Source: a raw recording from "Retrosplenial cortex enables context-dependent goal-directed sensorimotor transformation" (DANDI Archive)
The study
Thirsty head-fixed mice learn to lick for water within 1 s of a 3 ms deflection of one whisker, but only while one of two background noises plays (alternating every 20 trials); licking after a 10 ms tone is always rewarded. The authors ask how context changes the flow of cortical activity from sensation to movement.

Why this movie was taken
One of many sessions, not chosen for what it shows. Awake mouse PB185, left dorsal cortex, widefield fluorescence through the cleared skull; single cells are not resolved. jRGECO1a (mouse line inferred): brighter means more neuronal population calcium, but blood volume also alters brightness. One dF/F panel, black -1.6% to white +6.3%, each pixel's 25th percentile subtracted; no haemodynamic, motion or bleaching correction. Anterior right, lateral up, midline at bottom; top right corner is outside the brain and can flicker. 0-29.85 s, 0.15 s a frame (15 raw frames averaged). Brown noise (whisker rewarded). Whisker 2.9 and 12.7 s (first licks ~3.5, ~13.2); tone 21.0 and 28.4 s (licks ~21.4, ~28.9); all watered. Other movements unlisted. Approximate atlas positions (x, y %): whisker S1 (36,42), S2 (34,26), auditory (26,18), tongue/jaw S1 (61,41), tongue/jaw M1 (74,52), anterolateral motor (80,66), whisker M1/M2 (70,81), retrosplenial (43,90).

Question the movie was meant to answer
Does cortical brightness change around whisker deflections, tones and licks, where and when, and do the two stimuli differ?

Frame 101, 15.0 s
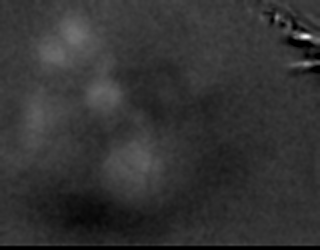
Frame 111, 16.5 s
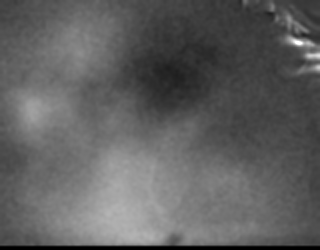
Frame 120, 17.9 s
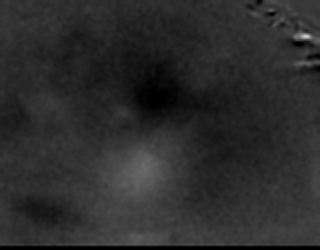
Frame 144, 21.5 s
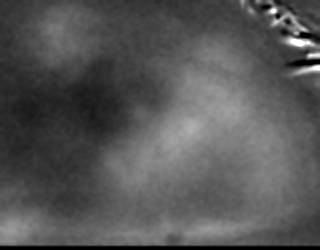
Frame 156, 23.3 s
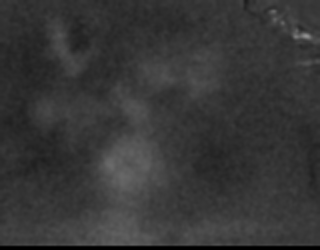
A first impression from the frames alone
Unlisted auditory activity repeats the two-focus layout of the tone response, including just before the last tone. At 28.5 s, just after the tone, two adjoining auditory foci are bright. Two weaker foci lie at nearly the same positions at 28.1 s, before the 28.4 s tone, and again at 15.0 s with no tone listed. Inference: ongoing activity may reuse the modules that the task tone drives. The cause could be fixed auditory fields being excited as units, reactivation, or anticipation. Brown noise and self-made sounds are simpler drivers. The notes called the foci spontaneous but did not compare their layout with the evoked one.

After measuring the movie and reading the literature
Unprompted hearing-area activity sometimes resembles the tone response
In one awake mouse, a minority of brief flashes of activity in the hearing part of the cortex, with no task tone listed, light up about the same two neighbouring spots as the tone does, but most flashes look different and nothing shows that the mouse is expecting or replaying the tone.

Limits first: this is one mouse, two usable sessions and three tones. The tests that would settle the cause (recorded sound, a frequency map, untrained sessions) cannot be run, and the test for preferential reuse of the tone pattern came out against it.

The auditory cortex of this awake mouse is active in short bursts between listed stimuli. At 15.0 and 28.1 s two adjoining spots, about 0.7 mm apart, light up within a few pixels of those at the 28.5 s tone response. The first reader's frames are therefore right. Across the clip it is a minority pattern: 6 of 26 unlisted auditory events match the tone frame of another session of the same mouse, and 3 of 26 also show a clear dip between spots. In that session 4 of 26 match the main movie's tones, 2 of 26 with a dip. Mirrored templates match none. The main movie's own tones are less two-spotted than the reader implied: one has no dip and one a shallow dip.

Processing is an unlikely source. Subtracting each pixel's percentile adds only a fixed pattern, and frame differences that cancel it still match in the main movie (r 0.55-0.72). In the other session they are weaker (0.26-0.51), and the clip mean itself resembles the template (0.47), so part of the match is general auditory structure. Averaging 15 raw frames could merge two spots that fire in sequence, so simultaneity is untested. The clip was not chosen for this.

The interpretation survives only as overlap. Tissue driven by the tone is also active at other times. But 9 of 26 and 12 of 26 events match poorly, and unlisted frames used as templates explain the other session as well as the tone does. The tone shape is one of several that auditory cortex takes. Anticipation is not supported: a simple test gave p=0.023, but circular shifts give 0.065, or 0.17 with the third tone, which had no precursor. Licking, valve or noise sounds could drive some events.

The simplest account is that fixed auditory fields are excited as units by several inputs. Several foci for one tone are expected in mice, and a review says that spontaneous slow waves reflect functional connections of auditory cortex. The nearest paper opened finds evoked and ongoing assemblies distinct in awake mice at cell level; what is left as new is a coarse overlap in one mouse. The source paper, in the passages read, does not make this comparison.

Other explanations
1. Unrecorded sounds (spout, valve, licking, noise fluctuations) drive the same fields. Cannot be tested without recorded sound; about 40% as driver of at least some events, and compatible with the main explanation. The 4.8 and 15.0 s events come 1.3 and 1.8 s after first licks; one in rec_16214008 comes 0.15 s after a first lick. Other events have no listed cause.

2. Anticipation. For: scores before the two main tones are at the 77-88th percentile of all moments, and a random-pair test gives p=0.023, or 0.012 with the whisker trials added, post hoc and ignoring autocorrelation. Against: circular shifts, which respect autocorrelation, give p=0.065 for the two tones and 0.17 for all three; 1 of 3 tones (rec_16214008) has no precursor (4th and 19th percentile), while a whisker trial there scored higher (93rd and 81st). Intervals vary and trial order is pseudo-random. About 5%.

3. Reactivation due to training. Untested: needs pre-training data. Template specificity gives no support. About 5%.

4. Fixed optics or map structure, such as a vessel splitting one blob. For: clip mean resembles the template (r 0.47), so part of the match is general auditory structure. Against: other shapes in the same pixels, and no relation to global brightness. About 15% as main cause.

5. Blood volume or movement: no haemodynamic correction, so not excluded outright; fast focal kinetics disfavour it. About 3%.

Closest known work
Nearest opened: PMC9534770 (Filipchuk 2022, passages). Same question, ongoing versus sound-evoked events in mouse auditory cortex. At cell level they are distinct in wakefulness and alike under anaesthesia. Left as new: a coarse field-scale overlap in an awake task mouse, in a minority of events; the scales differ, so no contradiction.

PMC5174115 (review, passages): spontaneous slow-wave activity reflects functional connections in auditory cortex, citing Farley and Noreña 2013 and Mohajerani 2013; same principle, other brain state. Those originals (PMC6619509, PMC3928052) could not be opened, so they may already contain this.

PMC4770424 (passages): six mouse auditory fields; 5 and 30 kHz tones give responses in AAF, AI and AII, so several foci for one tone are expected. Anaesthetised, no spontaneous comparison.

PMC12866753 (abstract only): evoked and spontaneous activity in distinct subspaces when awake.

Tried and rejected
Anticipation: circular-shift p 0.065 and 0.17, absent before 1 of 3 tones. Preferential reuse of the tone pattern: no better than unlisted-frame templates. Broad-scale template: unspecific, since a 180° rotation matches nearly as often (16% against 18% of frames). Static pattern from the percentile subtraction: rejected for main by difference frames; weaker in rec_16214008. Repeated frames and saturation: none that matter. Laser movie as replicate: confounded.

Not possible here: sound record, frequency map, pre-training or non-task data, raw 100 Hz frames.

